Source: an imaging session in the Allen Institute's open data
# Inhibition in visual cortex changes hands slowly when a mouse stops running

When this mouse stopped running, the inhibitory neurons of its visual cortex did not switch state together. Some went quiet as the wheel stopped. Others faded over several seconds. A third group, about one cell in nine and mostly near the surface, did the opposite: it began a slow climb that levelled off after about half a minute, and took many seconds to subside once the mouse set off again. A cortex that had rested for a minute therefore had a different mix of active inhibitory cells from one that had paused for a moment.

This could be seen because the mouse gave up its task. It was at a late stage of training, but it worked for only eight minutes and spent much of the remaining hour alternating between running and resting while familiar pictures flashed on. The session shows what the inhibitory network does with a well-known scene that the animal no longer acts on.

## The circuit and the experiment

Cortical inhibition comes from a few families of neurons. Parvalbumin (PV) cells restrain the cell bodies of excitatory neurons, and somatostatin (SST) cells restrain their dendrites. VIP cells mainly inhibit SST cells, which inhibit them in return. Neurogliaform cells, common near the surface, spread slow inhibition widely. Here all families carried the calcium indicator jGCaMP8s, with nothing to tell them apart. Every group below is defined by its activity, the groups partly overlap, and any family name attached to one is a guess.

The Allen Institute recording covers 438 inhibitory cells in the primary visual cortex of one four-month-old female. They lay in a column 400 µm wide, at eight depths from 30 to 300 µm, each imaged about 11 times a second. Activity is given as ΔF/F, the fractional rise in fluorescence above a cell's baseline.

For an hour, one of eight natural pictures flashed for 250 ms every 750 ms. After about a dozen showings the picture changed, and a prompt lick earned water. Five minutes of grey screen came before and after, and a 30-second film, shown ten times, closed the session.

The mouse caught 23 of 38 changes in roughly the first eight minutes, starting to lick at only 5% of unchanged flashes. It then caught 5 of 299. From the sixteenth minute it ran 63% of the time and took 13 long rests, lasting 19 to 111 seconds.

## Three speeds of following the body

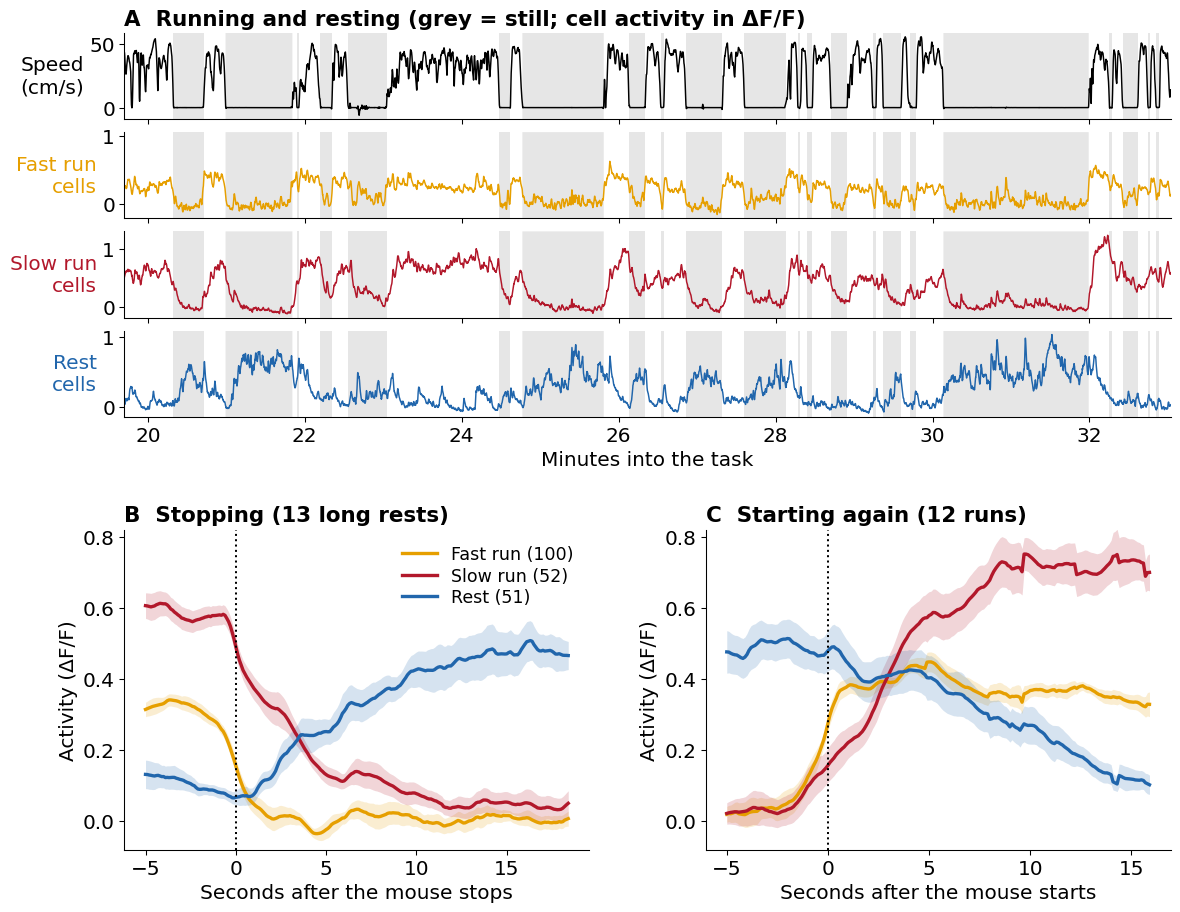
Running raised the activity of 70% of cells and lowered it in 14%. That much is expected. Less expected was the range of timing among the 263 cells most tightly tied to locomotion (correlation stronger than 0.4, a level that cells rarely reached when the running record was shifted in time).

One hundred "fast run cells" followed the wheel with a time constant of half a second or less, and were halfway down by the moment it stopped. Fifty-two "slow run cells" had time constants of three seconds or more and were halfway down about two seconds after the stop. Another 60 fell in between, so these are two ends of a range. Cells largely kept their place in that range from one half of the run-and-rest period to the other (rank correlation 0.82).

The 51 "rest cells" were slower still, with a median time constant of roughly 12 to 16 seconds. They averaged 0.11 during sustained running, 0.18 at two to five seconds into a rest, 0.46 at ten to twenty seconds, and 0.63 beyond forty. The group rose in all 13 long rests and preferred rest under all eight pictures. It made a poor clock, however: single rests were full of swells and dips, and beyond twenty seconds its activity said almost nothing about elapsed time. Forty-two of the 51 lay within 150 µm of the surface. Almost no cell gave a strong, immediate signal for stillness: 49 of the 51 had time constants of at least four seconds.

Sluggish fluorescence does not explain the climb, because in all three groups the response to a picture change fell by half within a second. It did linger about twice as long in slow run cells as in fast ones, so slow calcium clearance may add to their lag. Nor does stray light from surrounding fibres, the neuropil, explain the climb. It typically brightened with running, whereas 50 of the 51 rest cells preferred rest even before it was subtracted.

Other work suggests a mechanism. After a mouse stops, noradrenergic axons in cortex quieten quickly, while cholinergic activity and pupil size decay slowly (Reimer et al., 2016). Inhibitory subtypes differ in their acetylcholine receptors, and some superficial ones, including a neurogliaform subtype and a layer 1 VIP type, are most active in quiet, synchronized states (Bugeon et al., 2022). A reasonable guess is that slow run cells ride the ebbing acetylcholine and rest cells are gradually released by it. They would then be reporting falling arousal, with elapsed time as a by-product. No pupil measurement was available to check this.

Rest cells also rose, to 0.54, during the single long rest in front of a grey screen. They then sank back to 0.19, but dips as deep occurred in a few rests with pictures. And stillness is not their only drive, for the film excited them strongly even while the mouse ran.

## A long rest is followed by a surge

Because the groups move at different speeds, they overlap when running resumes. Fast run cells came on at once, while rest cells needed about eight seconds to fall halfway. For those seconds the inhibition of rest and the inhibition of running were present together.

In the first few seconds of the 12 runs that followed a long rest, the whole population averaged 0.38. It averaged 0.23 in 52 runs after shorter pauses, and 0.29 in sustained running. Vigour was not the reason, since the mouse ran somewhat slower after long rests (29 against 34 cm/s). Lingering rest cells were only part of it: the other cells alone gave 0.37 against 0.25 (p = 0.002).

The surge came mostly from the five rests of a minute or more, which were followed by 0.45, against 0.31 for the other seven. Two of the 12 runs lacked it, slow run cells took no part, and over all starts it was only loosely related to the length of the preceding rest. One possibility is that rousing from deep rest releases a larger burst of neuromodulator. Another is that the cells recover, during rest, from adaptation to their running input.

## Stillness mutes a repeated picture but lets a change through

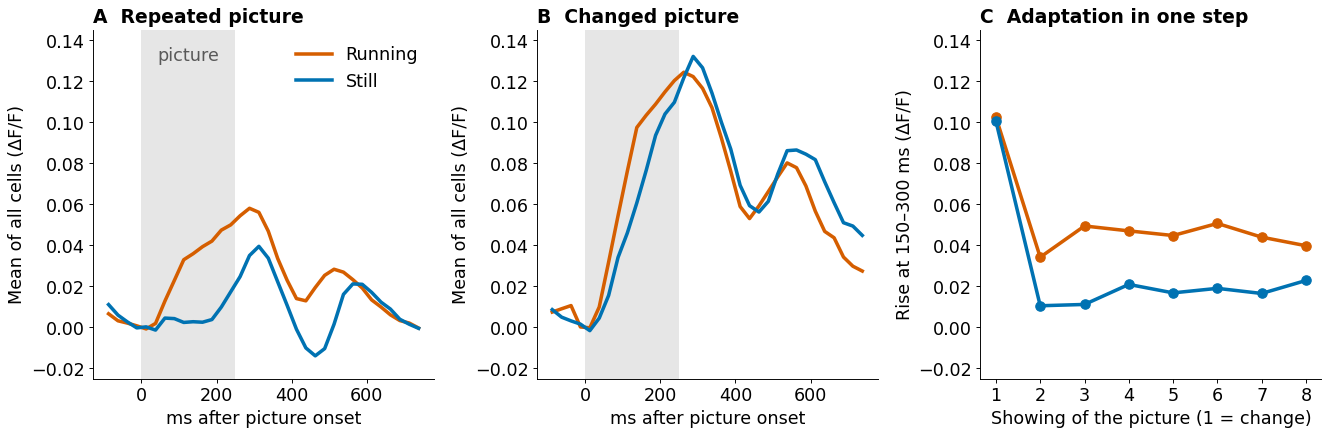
State also altered the shape of the visual response. During running, a repeated picture drove the population to half its peak in about 100 ms. During stillness this took about 245 ms, nearly the whole flash. The peak came at nearly the same time but was a third smaller. What vanished was the early response, 75 to 175 ms after onset, which fell from 0.033 to 0.003. It was smaller at rest in 161 of the 166 clearly flash-driven cells, and the delay held for six of the eight pictures.

A changed picture lost nearly as much of its early response, which fell from 0.085 to 0.058, but it had more to spare and soon caught up. It peaked at 0.12 during running and 0.13 during stillness, and stillness delayed it by only 50 ms. Adaptation was complete by the second showing in both states, but went much deeper at rest. Between 150 and 300 ms, a change evoked about twice the response of a repeat in the running mouse, and about six times in the still one.

Running therefore did not act as a simple volume control on these cells, which would have scaled changes and repeats alike. It added a similar early boost to both, and for a repeat that boost was nearly the whole early response. A plausible mechanism is that repetition weakens the excitatory input for that particular picture, so that it fires the cells promptly only when arousal has brought them close to threshold. Fresh input would be strong enough in either state, though slower to take effect at rest. The rest cells are unlikely to be the cause, because the delay was fully developed three to ten seconds after a stop, when they had much of their climb still ahead.

The response formed two humps in both states, most distinctly at rest, when they came at about 310 and 560 ms. Familiar stimuli are known to evoke a rhythm near 5 Hz in this area (Gao et al., 2021), and the humps may be related. But the flash also lasted 250 ms, so delayed responses to its start and end would look the same.

## The change signal outlasts the will to lick

After the mouse quit, 345 of the 438 cells (79%) still responded more to a changed picture than to the flash before it, and only one responded less. The neuropil carried the same signal, but about 60% of cells kept it when that light was subtracted in full. Across 288 ignored changes, the population distinguished a single change from the preceding repeat with 84% accuracy on held-out trials, where chance is 50%. The response to a change was 0.10 while the mouse worked and 0.10 after it stopped.

The animal itself still registered these events. When running, it slowed by 7 cm/s after an ignored change, against 1 cm/s after a repeat, and it was still doing so in the last twenty minutes. This braking cannot be what produced the neural signal, which was just as large when the mouse was already still. The failure to lick thus looks like lost motivation with vision intact. A change signal that arises from recovery from adaptation would need no motivation, which fits.

The response to repeats did decline over the hour. During running it fell from 0.062 in the first five minutes to 0.043 after the twentieth, then held steady. Habituation, loss of engagement, faster running and a drift in focus of 4 to 10 µm all overlapped in time and cannot be separated.

## Pictures exchange one set of inhibitory cells for another

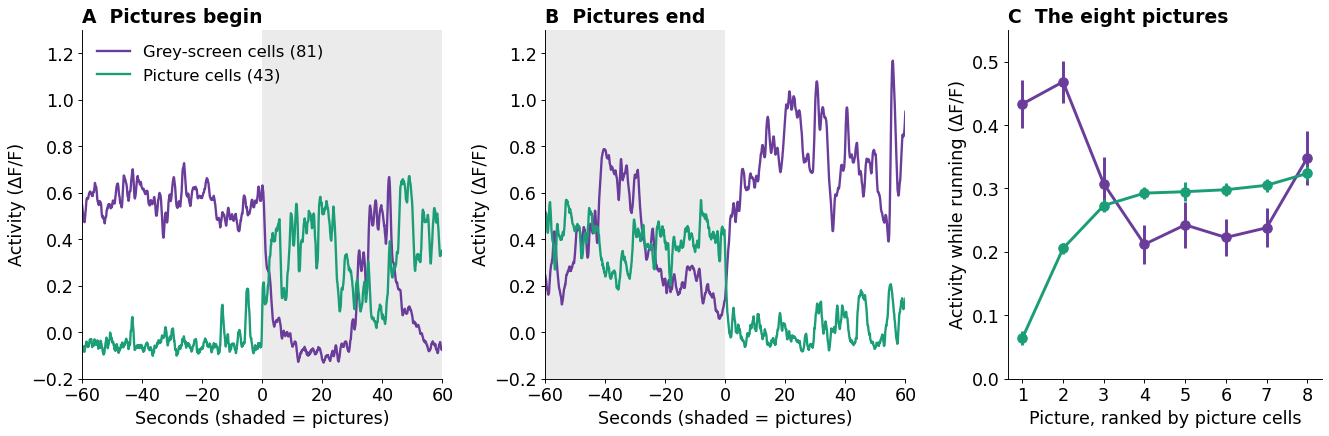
When the pictures began, mean inhibitory activity during running dipped briefly, as the mouse slowed and started licking, but averaged over several minutes it stayed near 0.20. That average hid an exchange. Eighty-one "grey-screen cells", 76 of them in the upper 185 µm, dropped from 0.52 to 0.11. Forty-three "picture cells", defined by preferring pictures to grey and pulsing with the flashes, rose from zero to 0.36. An hour later the exchange reversed: grey-screen cells went from about 0.35 to 0.72 and picture cells returned to zero. Both groups were chosen by these two transitions, but preferences at the two agreed well across all cells (correlation 0.68).

A similar opposition appeared among the pictures, in a stretch of the session separate from those transitions. One picture barely drove the picture cells and a second drove them only moderately, and 76 of the 81 grey-screen cells were more active under those two than under the other six. The mirror was imperfect, since the picture cells' best picture was the grey-screen cells' third best. Running speed was similar for all eight. Picture cells lost only about a quarter of their response on repetition, when the population as a whole lost over half, though they were partly chosen for responding to repeats. They could supply steady inhibition for as long as an effective picture kept returning.

This resembles the known rivalry between VIP and SST cells. VIP cells prefer weak stimuli and SST cells strong ones (Millman et al., 2020), and familiar pictures suppress VIP cells in this task (Garrett et al., 2020). The guess is that grey-screen cells are largely VIP cells, held down by SST cells among the picture cells.

Spontaneous fluctuations support this only in part. With picture and speed accounted for, 19 of the 43 picture cells dipped when the grey-screen cells rose (median correlation −0.36), as did only 6 of the other 395 cells. But the picture group as a whole was barely anticorrelated with them (−0.07), and only eight of its cells were negative before neuropil subtraction. If there is a direct rivalry, it involves a small subset.

## The film recruits the upper cells

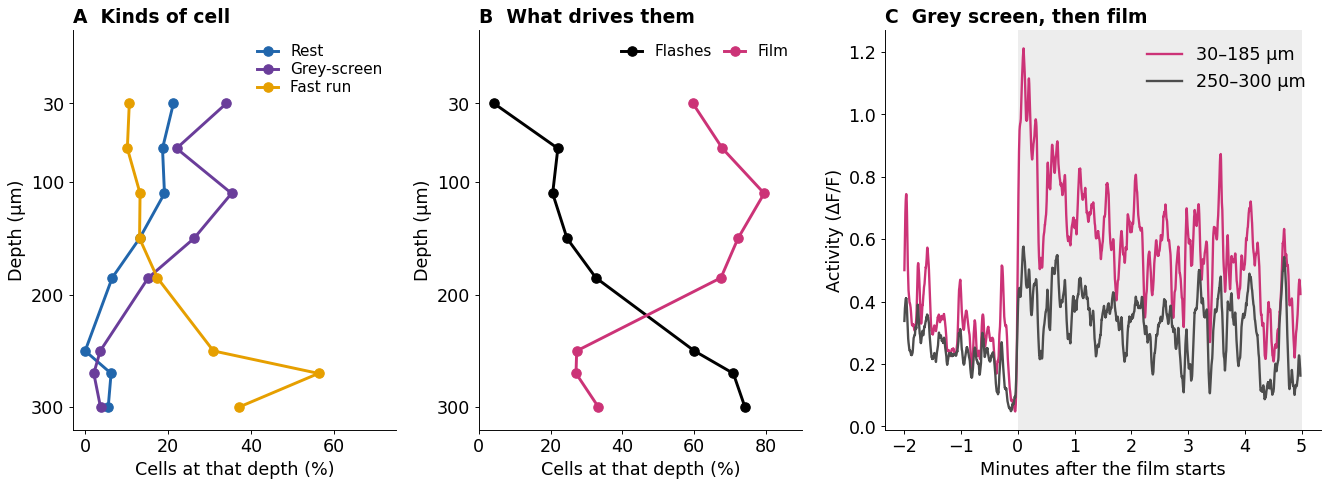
The network changed character between 185 and 250 µm. Below that step, 68% of cells rose by more than 0.05 with each repeated flash, against 21% above it. The deep neuropil also flashed twice as strongly, and subtracting it in full lowered these shares to 42% and 14%, leaving the step in place. Fast run cells made up 41% of the deep cells and 13% of the upper ones. The deep network was thus closely tied to the present flash and the present movement. PV cells driven by feedforward input are one candidate, although Bugeon et al. (2022) found the main PV type more active at rest.

Judged by the flashes, the upper cells looked weakly visual. The film overturned that impression. At matched running speed, and leaving out the film's first minute, they averaged 0.60 against 0.26 under the pictures. The deep average barely changed, at 0.36 against 0.33. Seventy percent of upper cells gained more than 0.1, whereas 29% of deep cells did so and about a third lost as much. The deep cells were not blind to the film: they followed its scenes as reliably as the upper cells (correlation about 0.8 between alternate showings), but their gains and losses cancelled. The neuropil brightened by a similar amount at all depths, so it did not create the step.

The film also overrode the preferences described above. Rest cells reached 0.65 during running, as high as in the longest rests. Grey-screen cells reached 0.80, a little above their level on grey, so visual pattern as such does not silence them. Their supposed rivals, the picture cells, rose too, from 0.29 under the pictures to 0.47. The film may simply bring enough excitation to outweigh the inhibition.

The upper cells' activity during running fell from 0.99 on the first showing to 0.57 on the fifth, and then roughly levelled off. Novel images are known to drive the VIP cells that familiar ones suppress (Garrett et al., 2020), so the fading part may reflect surprise and the lasting part motion. The session cannot settle this. The film interrupted a rest, it differs from the pictures in many ways, and the mouse may have seen it on earlier days.

## Shared fluctuations spread widely and are strongest near the surface

Inhibitory cells fluctuated together across the whole column. During running, with picture and speed accounted for, neighbours within 50 µm in the same plane correlated at 0.21, and cells more than 300 µm apart still correlated at 0.18. Even that small decline could come from shared neuropil. How deep the cells lay counted for more than how far apart they were. Cells in the top 110 µm correlated with one another at 0.26. Deep cells correlated at only 0.12 even within their own plane, no better than with the cells far above them (0.13).

Kind of cell mattered most. Two grey-screen cells over 300 µm apart correlated at about 0.36, and two such rest cells at 0.34, whereas a grey-screen cell and a picture cell within 50 µm of each other sideways were on average uncorrelated. Not every group moved as one: picture cells and fast run cells each correlated at only about 0.1 among themselves. Rest, slow run, grey-screen and picture cells formed no patches beyond chance. A guess is that grey-screen and rest cells, though interleaved with the others, listen through their own receptors to widely distributed inputs.

In this one mouse, then, each small patch of cortex held several inhibitory populations working on different time scales, and which were active depended on what was on the screen and on what the animal had done over the past half-minute. Excitatory neurons were not recorded, so what these handovers do to the cortex's output remains open.

